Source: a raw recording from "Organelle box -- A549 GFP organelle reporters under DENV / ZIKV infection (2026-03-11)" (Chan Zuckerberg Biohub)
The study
Live A549 human lung adenocarcinoma cells, each well carrying one GFP-tagged organelle marker, were imaged in 3D every 6 h by spinning-disk confocal under dengue virus, Zika virus or uninfected conditions (two control wells). With this marker there are 9 dengue, 9 Zika and 18 uninfected fields. Fields of one well may overlap and are not independent replicates.

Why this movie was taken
It is one of a systematic collection and was not chosen for what it shows; it may be uneventful. The well received dengue virus a few hours before filming; the dose is not given, and no channel reports which cells are infected. Left panel: GFP-MAP1LC3B (autophagosome marker), maximum projection that may not span the full cell depth, shown at gamma 0.7 with fixed contrast; the brightest parts can saturate. Right panel: the same field in label-free phase, one plane. 0.353 µm per pixel. Only 4 frames, at 0, 6, 12 and 18 h after the first frame, so cells can move, divide or detach unseen between frames. No correction for bleaching, drift or focus.

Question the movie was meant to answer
Do the distribution and brightness of GFP-LC3B, and the shape and number of cells, change over 18 h in a dengue-virus-treated well, and does any change differ from uninfected or Zika wells?

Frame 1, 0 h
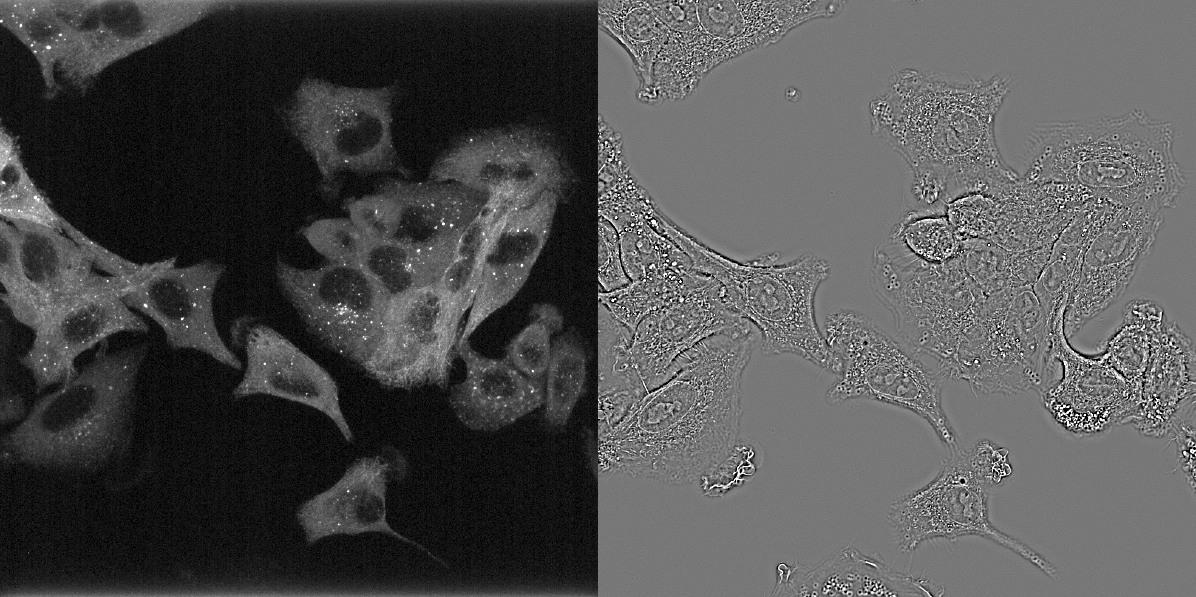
These A549 lung epithelial cells carry a steady load of autophagosomes within a large reserve of unused LC3B. Soluble LC3B-I fills the cytosol; when autophagy starts, it is conjugated to phosphatidylethanolamine and gathers on the growing membrane that encloses cargo, then is partly degraded after lysosomal fusion. Here most GFP-LC3B is diffuse, nuclei are darker, and each cell holds from a few to a few dozen puncta, some clustered beside the nucleus. The puncta are probably autophagosomes or autolysosomes, though protein aggregates can look alike. Because a punctum count reflects both formation and clearance, it cannot by itself measure flux. Fine fibrous texture in some brighter cells may be LC3B along microtubules.

Dengue replicates on remodelled ER membranes, and in other cell studies it induces autophagy and lipophagy while late infection can impair clearance. The experiment asks whether LC3B shifts from cytosol to puncta and whether cells survive.

The virus has had only hours to act, and infected cells are unmarked. Most cells are spread and attached, in islands or singly with trailing tails; a few are compact or strongly granular. Reporter level varies between cells, and one granular cell at the field's lower edge shows almost no GFP. This is a starting state, not evidence of a viral effect.

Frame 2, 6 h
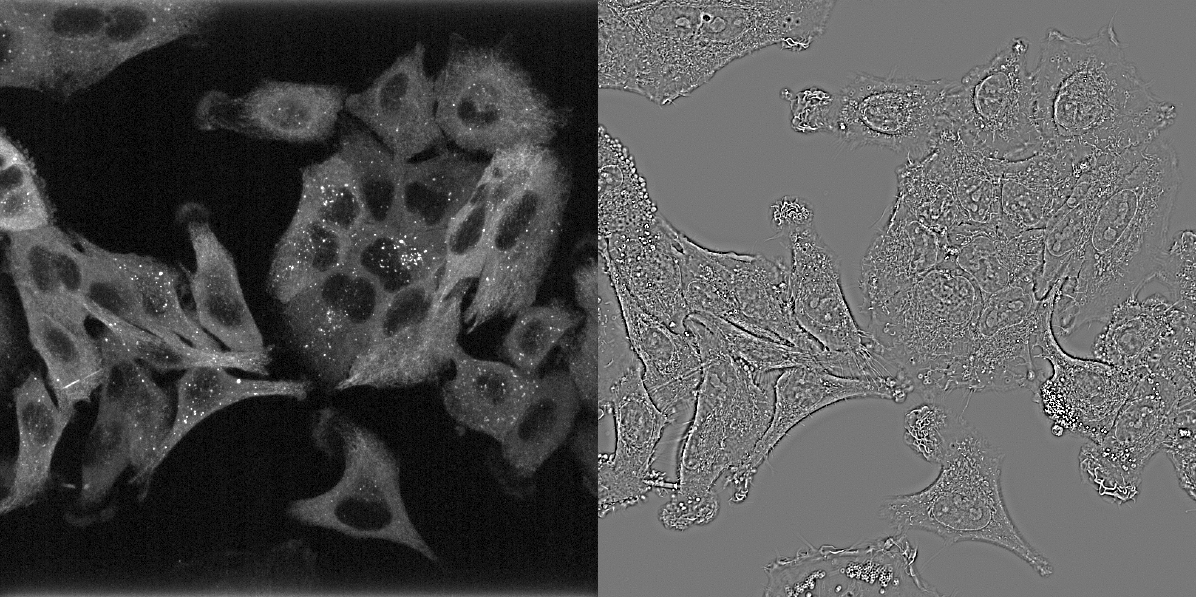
The cells remain attached, motile and apparently proliferating, while autophagosome load changes differently from cell to cell rather than rising uniformly. In the central island, a cell that had only a small group of GFP-LC3B puncta beside its nucleus now has a dense, bright cluster beside and over it; puncta near it rose from about 35 to 50, and those over the nucleus probably lie above or below it in this projection. A neighbour's perinuclear cluster has become sparser. Dynein-driven transport toward lysosome-rich perinuclear cytoplasm could gather such vesicles, but increased formation or slower clearance would look similar.

Both cells' nuclei look larger, from about 200 to 290 µm² in the first and 220 to 360 µm² in the second. This would fit progress through S and G2 phase, although flattening also broadens a nucleus.

The two compact, punctum-poor cells at the island's edge have probably flattened into the two spread cells there now, which hold many puncta. They may have been recent daughters restoring autophagosomes after mitosis, though the division was not seen. More cells now border the island, through migration, division or both.

Puncta per unit of cell area are unchanged across the field, cytosolic LC3B remains abundant, and widespread rounding or loss is absent. Ordinary turnover could explain this without dengue.

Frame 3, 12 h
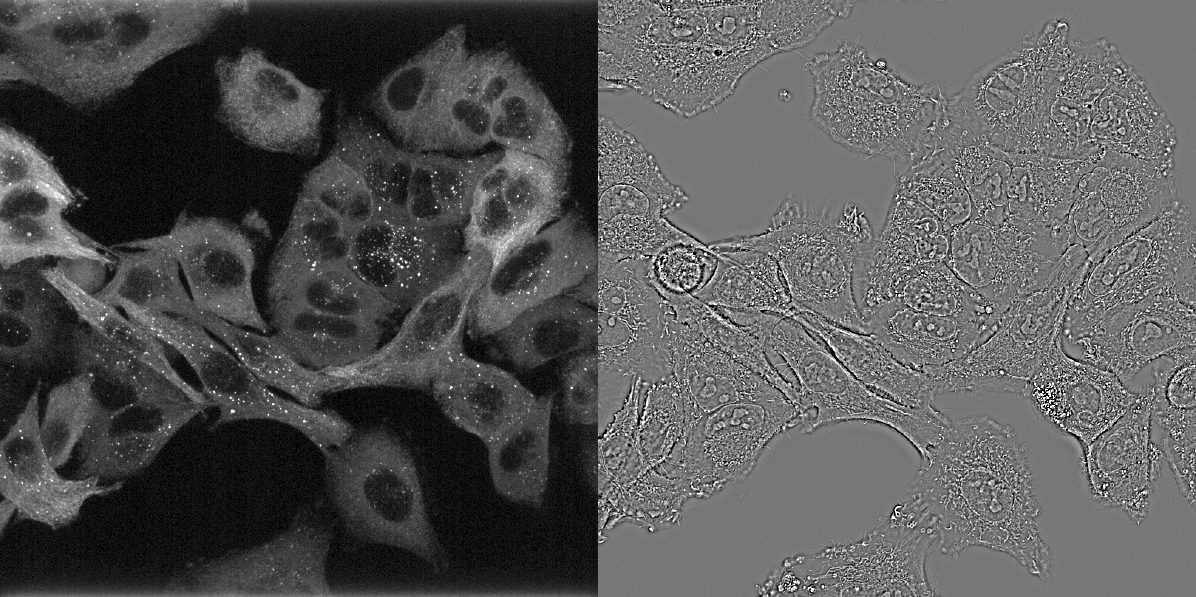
The cells are filling gaps and probably dividing within the island, and autophagosome load still differs from cell to cell. Where the island's lower cell had one large nucleus, two narrow nuclei now lie side by side, each about 170 to 190 µm² against 360 µm² before, with a small group of GFP-LC3B puncta beside each. This halving fits division, with the daughters sharing the autophagosomes; mitosis itself fell between frames. In other cells autophagosome formation stops at the onset of mitosis and resumes afterwards (PMC7138195).

The neighbouring punctum-rich cell has gained load, from about 50 to 70 puncta, now more scattered around and over a still larger nucleus, so the tight gathering was not permanent.

Elongated cells lie aligned between the left group and the island, extending the tapered, punctum-bearing cells already there at 6 h. Several carry many puncta strung along their cytoplasm, perhaps on microtubules. This could mean more formation, slower lysosomal clearance or the arrival of punctum-rich cells, since identities are uncertain. Flatter, dimmer cells lie alongside them.

One cell among the left group has rounded up. Its GFP is smooth, without obvious puncta or a dark nucleus, which fits mitosis, when the nuclear envelope opens, although early death is possible. The position of the almost GFP-negative granular cell at the lower edge now holds a spread cell with clear GFP, by recovery or replacement. Widespread cell loss is still absent, and nothing here is specific to dengue.

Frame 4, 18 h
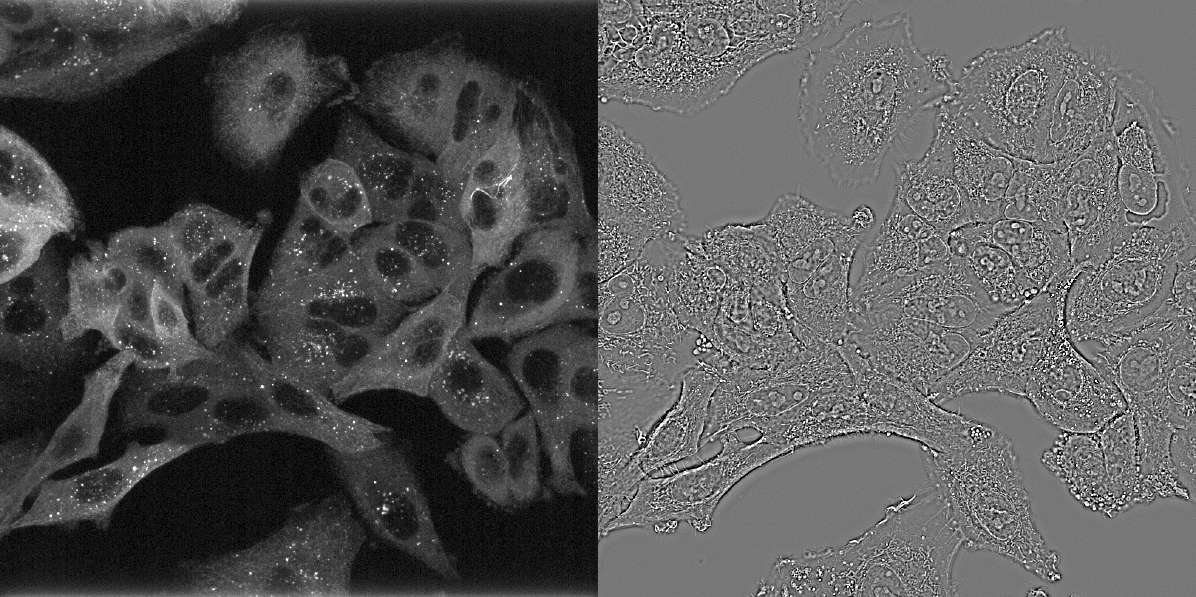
The cells have kept spreading and rearranging, and most probably dividing, without a field-wide switch of LC3B into puncta. The island's punctum-rich cell is no longer recognizable: two compact cells with smaller nuclei and prominent nucleoli occupy its place, each with GFP-LC3B puncta, and their nuclei together roughly match the area of the former large one. It has therefore probably divided and shared out its autophagosomes, although neither mitosis nor parentage was seen.

Just below, the probable daughters seen at 12 h have drawn apart, and each now has a dense group of puncta beside its nucleus, so load has risen again there.

The rounded cell is gone. A crowded patch of small, attached and partly overlapping cells lies beside its former position, which favours mitosis over death. Two compact, closely paired, punctum-poor cells below the island may also be recent daughters.

The elongated, punctum-rich cells have lost their parallel arrangement. A broad, dim band with several nuclei and fewer puncta now spans the gap. It may be the flat, dim cells that lay beside them at 12 h, since an elongated punctum-rich cell still lies at the band's left end. Migration therefore explains the local drop at least as well as autophagosome clearance. The band's smooth concave edge suggests actomyosin tension between adhesions.

Cytosolic LC3B persists, somewhat dimmer on average, and most cells remain attached. Without an infection marker or flux measurement, none of this can be assigned to dengue.

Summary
These A549 cells keep a reserve of cytosolic LC3B and attach part of it to autophagosome membranes, which are later cleared through lysosomes. GFP-LC3B puncta therefore reflect the balance of formation and clearance, and some may be aggregates. At 0 h every clearly labelled cell had a diffuse pool and most had puncta. In one central-island cell a small punctum group grew by 6 h and again by 12 h, when it was also more scattered; by 18 h two cells with smaller, punctum-bearing nuclear regions lay in its place, so it probably divided. Its neighbour's single large nucleus had already been replaced by two of half the area between 6 and 12 h, each with a share of the puncta, and both had dense groups again at 18 h. Elongated punctum-rich cells spanned the gap between islands at 12 h, and a broader, dimmer band at 18 h, probably through cell movement. Meanwhile the cells spread and filled more of the field, though gaps remained. Compact pairs, a rounded cell at 12 h and a crowded patch at 18 h also fit continued division; mitosis was never directly seen. The cells thus rearranged and shared autophagosomes locally while remaining largely attached.

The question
Partly. In this field diffuse GFP-LC3B persists and puncta differ strongly between cells, but bright puncta per 1000 µm² of cell area stay near 23 to 26 throughout: there is no field-wide shift into puncta. Mean GFP in labelled cells is nearly steady to 12 h, then falls about 11%; bleaching, focus and the spread of dim cells were not excluded. Cells spread, elongate and crowd, labelled area rises from about one third to over half of the field, and cell number appears to rise without widespread loss. A second dengue field, three uninfected fields from two wells and one Zika field were compared. Punctum density was 20 to 24 in the other dengue field, 20 to 40 in uninfected and 29 to 31 in Zika fields, so this field is within the uninfected range. The Zika field had the largest share of signal in puncta at 18 h. Between 12 and 18 h mean GFP fell about 6 to 12% in the three virus-treated fields and 2 to 6% in the uninfected ones, and labelled area grew more in the uninfected. This is only a lead, from few fields and single virus wells. Dengue serotype 2 has been reported to increase LC3 puncta in A549 cells (PMC8540618); with no infection marker, not seeing that here does not show that dengue has no effect.

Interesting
1. The granular cell at the lower edge is almost GFP-negative at 0 h and barely above background at 6 h; a spread cell there has clear GFP and some puncta at 12 h, and more by 18 h. Some large granules remain at its margin, which fits one cell regaining reporter, but most of the cell lies outside the field and a labelled cell may have moved in. Confidence in either is low. Minute-scale tracking with lipid, lysosome and viral-antigen stains would test this.

2. Several cells carry ruffled or blebbed, refractile caps at their ends, conspicuous at 0 and 6 h and fewer later. Uninfected cells carry similar caps at 0 and 6 h, so they need no virus; retracting edges, macropinocytic ruffles or a handling response remain possible. Faster imaging with actin and dextran-uptake labels would distinguish these.

3. Some nuclei look lobed or multiple in GFP, notably in the upper part of the island at 12 h. In several cells phase shows a single oval nucleus, so LC3B-containing cytoplasm above or below it explains much of the lobing, and uninfected fields show the same appearance. True multinucleation is uncertain; DNA and membrane labels in the full 3D stack would decide.

4. At 18 h one bright cell at the island's outer side has strongly GFP-positive strands curving around a dark nucleus-like area. They could be a membrane fold or cell overlap, or a sheet-like LC3B structure; confidence is low. A membrane dye in 3D with an autophagosome-initiation marker would tell.

